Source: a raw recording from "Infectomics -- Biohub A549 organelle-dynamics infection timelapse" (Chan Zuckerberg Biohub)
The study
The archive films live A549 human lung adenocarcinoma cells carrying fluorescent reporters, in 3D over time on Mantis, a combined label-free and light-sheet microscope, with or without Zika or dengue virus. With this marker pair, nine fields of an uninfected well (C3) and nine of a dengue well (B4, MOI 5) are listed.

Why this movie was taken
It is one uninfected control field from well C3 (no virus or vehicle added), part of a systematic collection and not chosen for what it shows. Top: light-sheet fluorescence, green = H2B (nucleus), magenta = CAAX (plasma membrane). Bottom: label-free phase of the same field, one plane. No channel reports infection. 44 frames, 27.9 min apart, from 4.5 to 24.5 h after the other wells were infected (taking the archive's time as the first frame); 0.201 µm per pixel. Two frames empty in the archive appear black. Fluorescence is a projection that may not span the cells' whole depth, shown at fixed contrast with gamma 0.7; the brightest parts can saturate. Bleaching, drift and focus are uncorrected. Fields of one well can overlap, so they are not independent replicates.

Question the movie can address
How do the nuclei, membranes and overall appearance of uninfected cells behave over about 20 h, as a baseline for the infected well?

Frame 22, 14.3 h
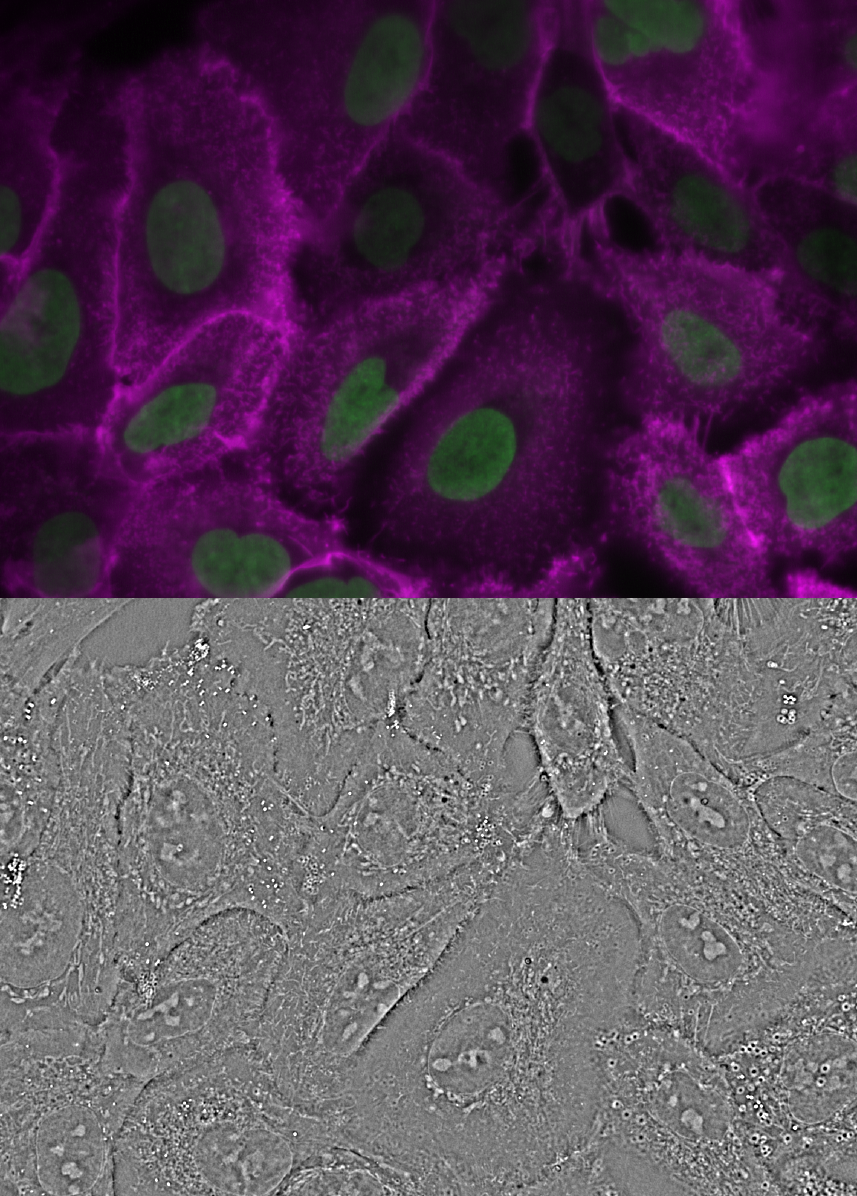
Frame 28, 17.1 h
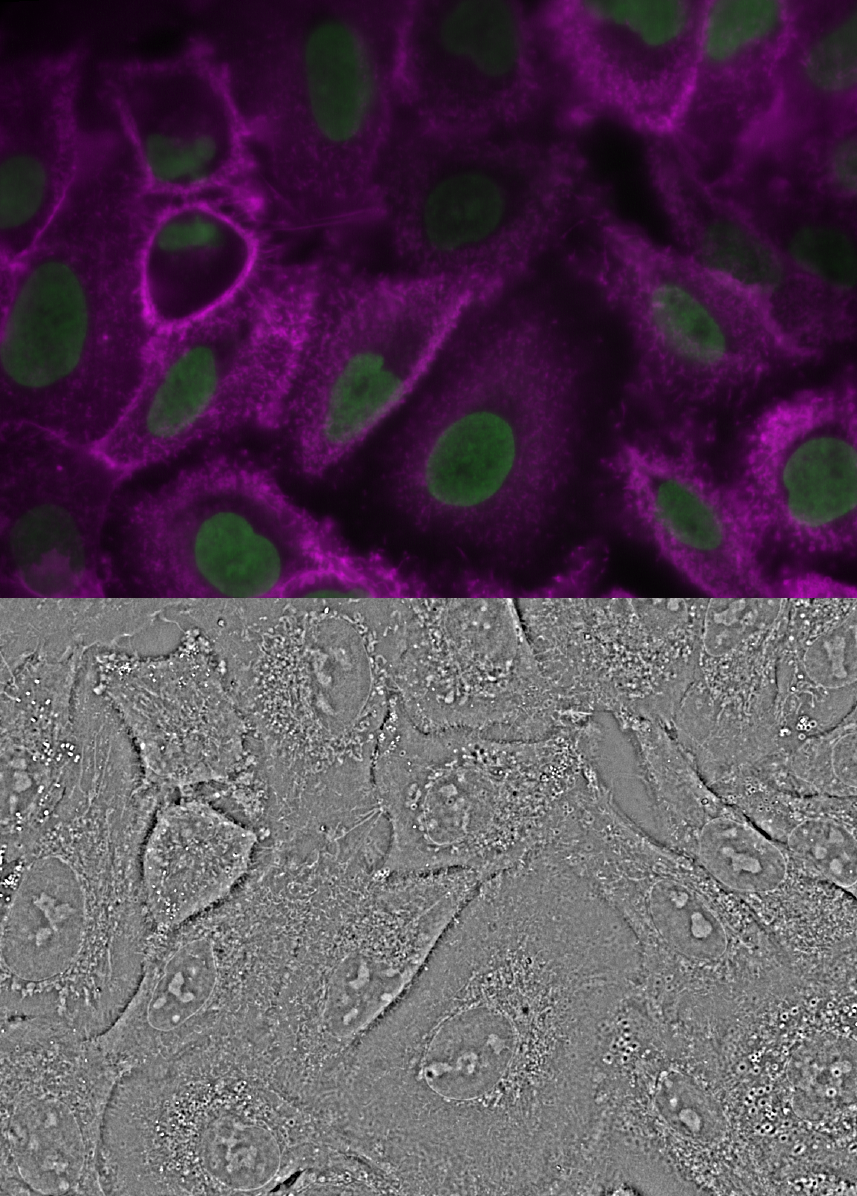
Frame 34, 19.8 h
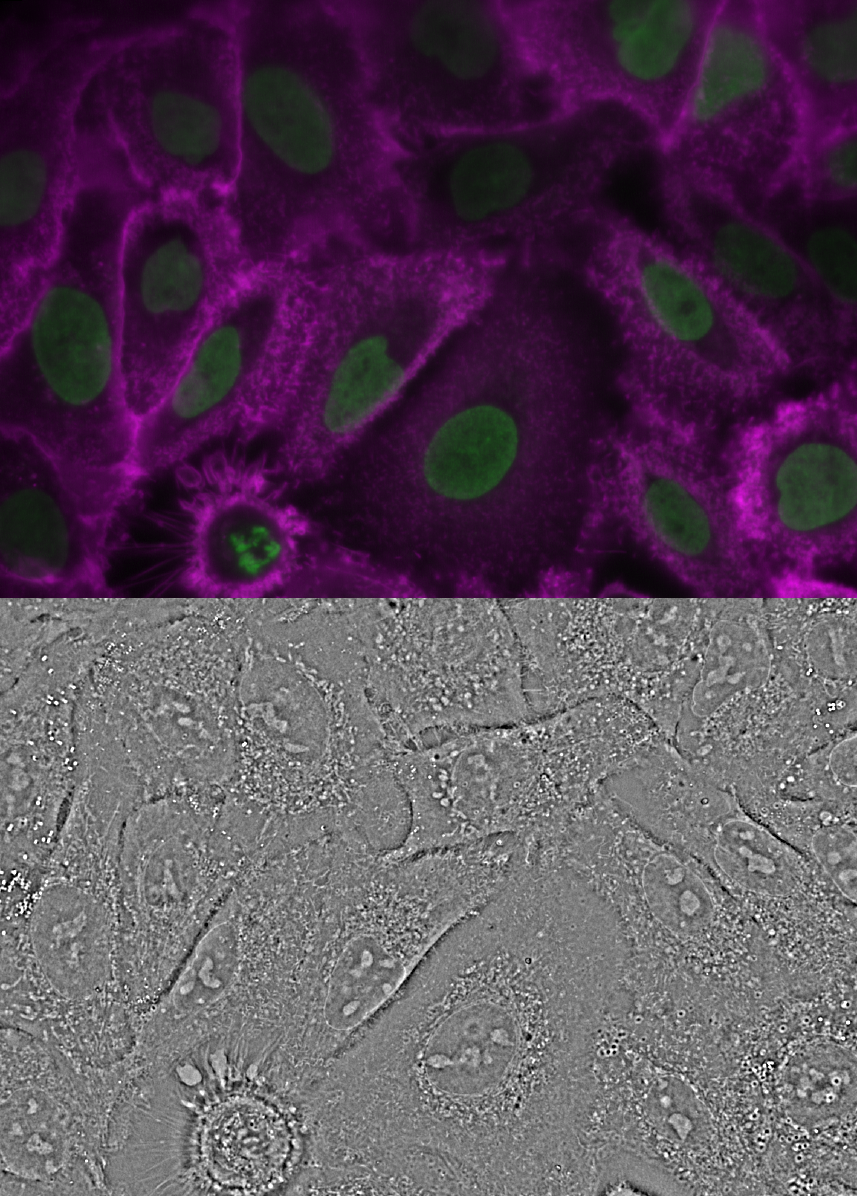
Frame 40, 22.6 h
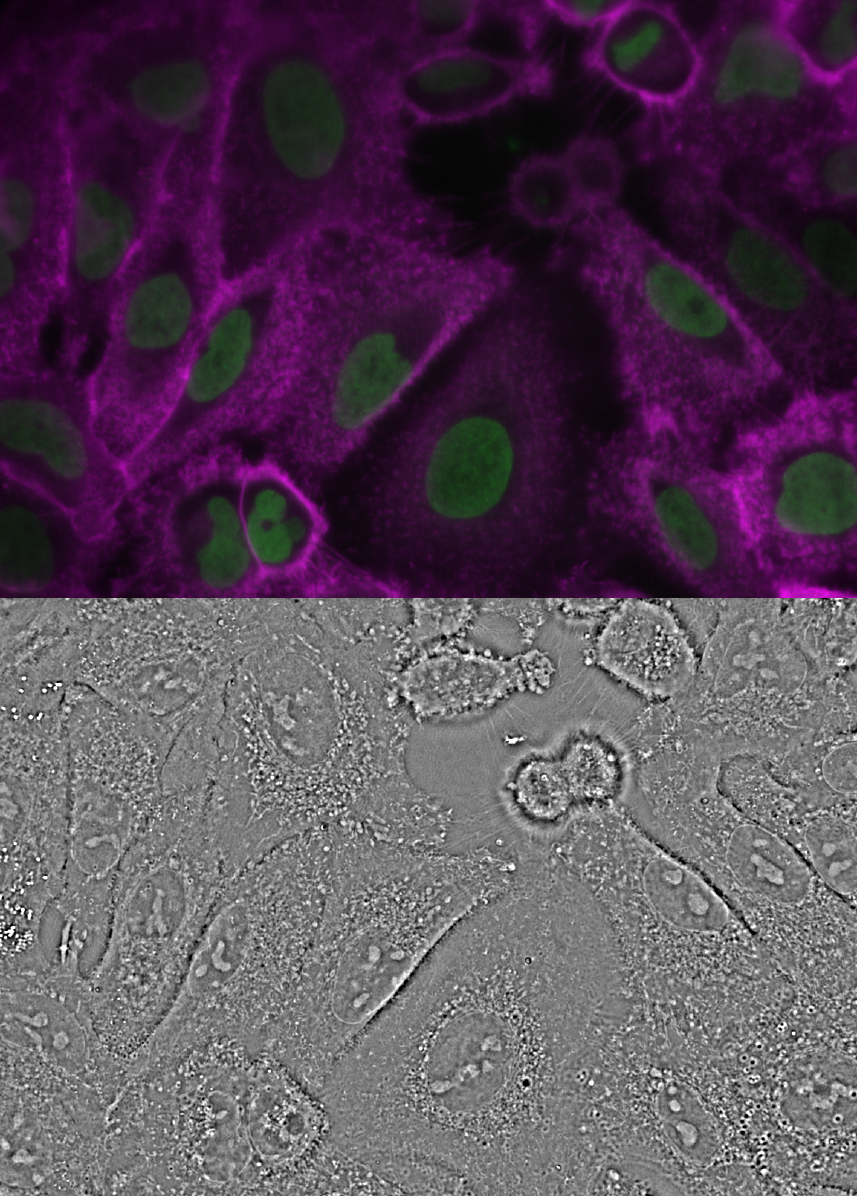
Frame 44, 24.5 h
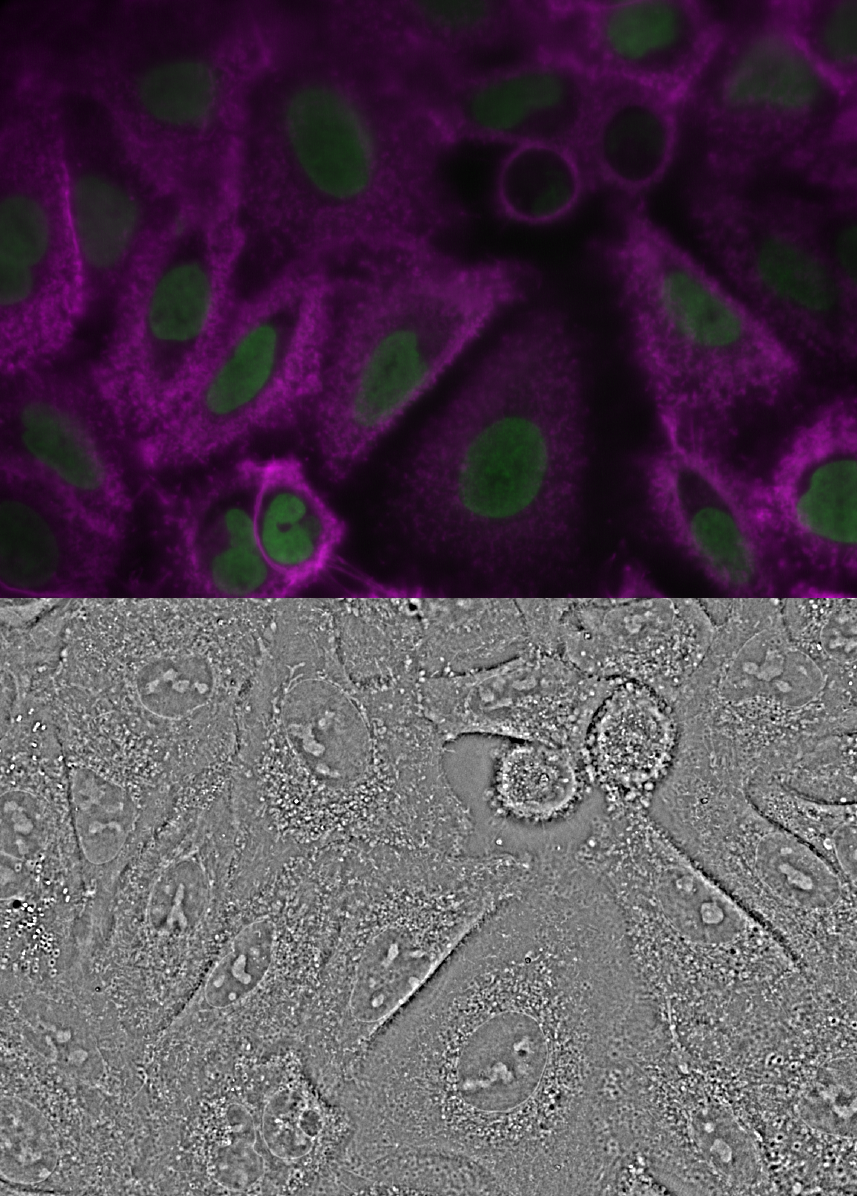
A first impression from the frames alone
Uninfected cell cleaves 28 min after its chromosomes look scattered, leaving misshapen nuclei and a probable micronucleus. Seen: at 19.4–19.8 h H2B forms separate clumps around a clear centre, not a tight plate. By 20.3 h the cell has cleaved. To 24.5 h one daughter keeps a constricted nucleus, and the other keeps a nucleus curved around a hole with a separate round H2B body beside it. Known: lagging chromosomes can rebuild their envelopes apart from the main mass. Inference: segregation was faulty, perhaps through a multipolar or tilted spindle, premature anaphase, or enclosure of a chromosome ring before compaction. This matters as a baseline because such nuclei could be blamed on virus in the infected well.

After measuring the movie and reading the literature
An uninfected cancer cell divides its chromosomes badly
In 1 of about 19 divisions watched in uninfected lung cancer cells, chromosomes stayed out of order for about an hour or more before the cell split into two with misshapen nuclei, one of them with a hole and what looks like a small extra nucleus beside it.

What could not be tested comes first: without a z-stack or spindle, kinetochore and lamin markers, the cause of this division error and the envelope of the small body remain unproven.

In 1 of about 19 uninfected mitoses counted by eye, a cell at the lower edge divided badly. It entered prophase at 18.5 h (f31). Over three frames its chromosomes formed no clean plate: a hook at f32, a piece off the plate at f33, an open ring at f34. By f35 it had cleaved, so breakdown to segregation took 56-112 min. Of the other uninfected mitoses, 12 had one condensed frame, one had none, three had up to two with unclear staging, and two could not be scored. The first reader's 28 min is the last interval only; premature anaphase is unlikely.

The daughters stayed abnormal for about 4 h: one nucleus constricted, the other with a hole and, beside it, a smooth body 3.6-4 µm wide. That body has 3-5 times the H2B of cytoplasm and a sharp edge, which favours a micronucleus. Its phase grey differed from the main nucleus at first, which does not.

The most likely account is spontaneous missegregation with uneven nuclear reassembly. The route through unaligned chromosomes is about even odds. Several measurements count against it. The off-plate piece joins the mass at lower thresholds; two of 14 other mitoses also had a small detached component, and only the f34 ring lies outside their range of compactness. An earlier ring in this movie gave whole daughters. Matching the piece's H2B to the small body failed its control. Solidity of these nuclei is low but not extreme, and the automatic hole test was unspecific. A multipolar spindle, light damage or the mother's notched nucleus could have contributed.

Projection could make the ring from a tilted plate, and could hide height differences or connections between the small body and the nucleus. It is unlikely to make the lasting hole, constriction and body together. Sampling every 28 min hides anaphase itself. Saturation and blank or split frames do not explain it.

The combination appeared in 0 of 5 other movies. Other errors did: a chromatin bridge in one uninfected field, and in the dengue fields a bridge and a very small sister nucleus. No virus effect can be judged. The practical point is narrow: such nuclei can arise here without virus.

The record has no paper. The nearest work opened, PMC9066052, shows misaligned chromosomes delaying mitosis and yielding micronuclei; PMC10822581 uses holed nuclei as an instability marker; PMC10035514 finds misaligned chromosomes form micronuclei less often than lagging ones. What remains new is one live A549 example.

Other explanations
1. Multipolar or transiently multipolar spindle resolving to two daughters, about 25%. For: clumps at f34, lobed daughters. Against: two daughters only; poles not visible.
2. Normal tilted plate plus projection, about 10%. For: ring at f5 in m-c and detached piece in c3-d gave whole daughters. Against: lasting hole, constriction and extra body, and three condensed frames.
3. Premature anaphase, about 5%. Against: mitosis was longer than its neighbours.
4. Round body is a vacuole, engulfed fragment or another cell's nucleus, about 10%. For: lower H2B than the main nucleus, phase unlike it at first, smooth while the sister nuclei are still compact. Against: H2B about 3-5 times cytoplasm with a sharp edge; present from f35 and staying in the right daughter.
5. Light damage contributing: cannot tell, no unexposed control. Strong light delays alignment in RPE-1 (PMC10620154).
6. Mother's prior abnormality contributing: cannot tell. Her nucleus was notched from about f8; no separate micronucleus seen.
Rivals 1, 5 and 6 can coexist with the best explanation.

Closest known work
Nearest, PMC9066052 (opened, passages): chromosomes misaligned outside the spindle zone become wrapped in membranes, delay mitosis (median breakdown-to-anaphase 66 against 27 min, RPE-1) and raise missegregation and micronuclei; they arise spontaneously in untreated HeLa. Same: off-plate chromatin, delay, small body. Differs: cell lines, mostly induced, membrane marker, finer time sampling; no toroidal nucleus in the passages read. Left as new: only a single A549 example with a holed nucleus in the same daughter.
PMC10822581 (opened, passages): toroidal nucleus as an instability marker complementing the micronucleus, detected in 80% of screened lines. Differs: a tool for scoring images; whether A549 was screened was not seen.
PMC10035514 (opened, passages): misaligned chromosomes are a major source of instability in breast cancer but form micronuclei less often than lagging or bridge chromosomes. This counts against the route proposed here.
PMC6505630 (opened, passages): lagging chromosomes form micronuclei with their own envelope; PtK1.
PMC10620154 (opened, passages): strong light prolongs mitosis, delays alignment; RPE-1.
PMC4350100 (abstract only): lobulated nuclei after YB-1 loss.
PMC3509025 (abstract only): transient spindle defects and segregation errors; fits rival 1.

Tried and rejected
H2B match between the off-plate piece (4.5-6.3%) and the small body (4.9%): rejected, since mirrored control discs gave 1.6-10.5%.
Automated holes and solidity: rejected as a baseline, since local thresholds made many false holes from nucleoli, texture and merged nuclei. The f38 and f40 hole calls come from this same test, so the hole rests mainly on the eye.
Watershed separation of the small body failed in most frames; hand-placed discs used.
CAAX as a test of nucleus against vacuole: rejected, cytoplasm patches included membrane.
Error rates of C3 against B4: rejected, too few mitoses and one well each.
Not run: blinded rescoring of mitotic length and daughter shape; z-stack count of masses and poles.

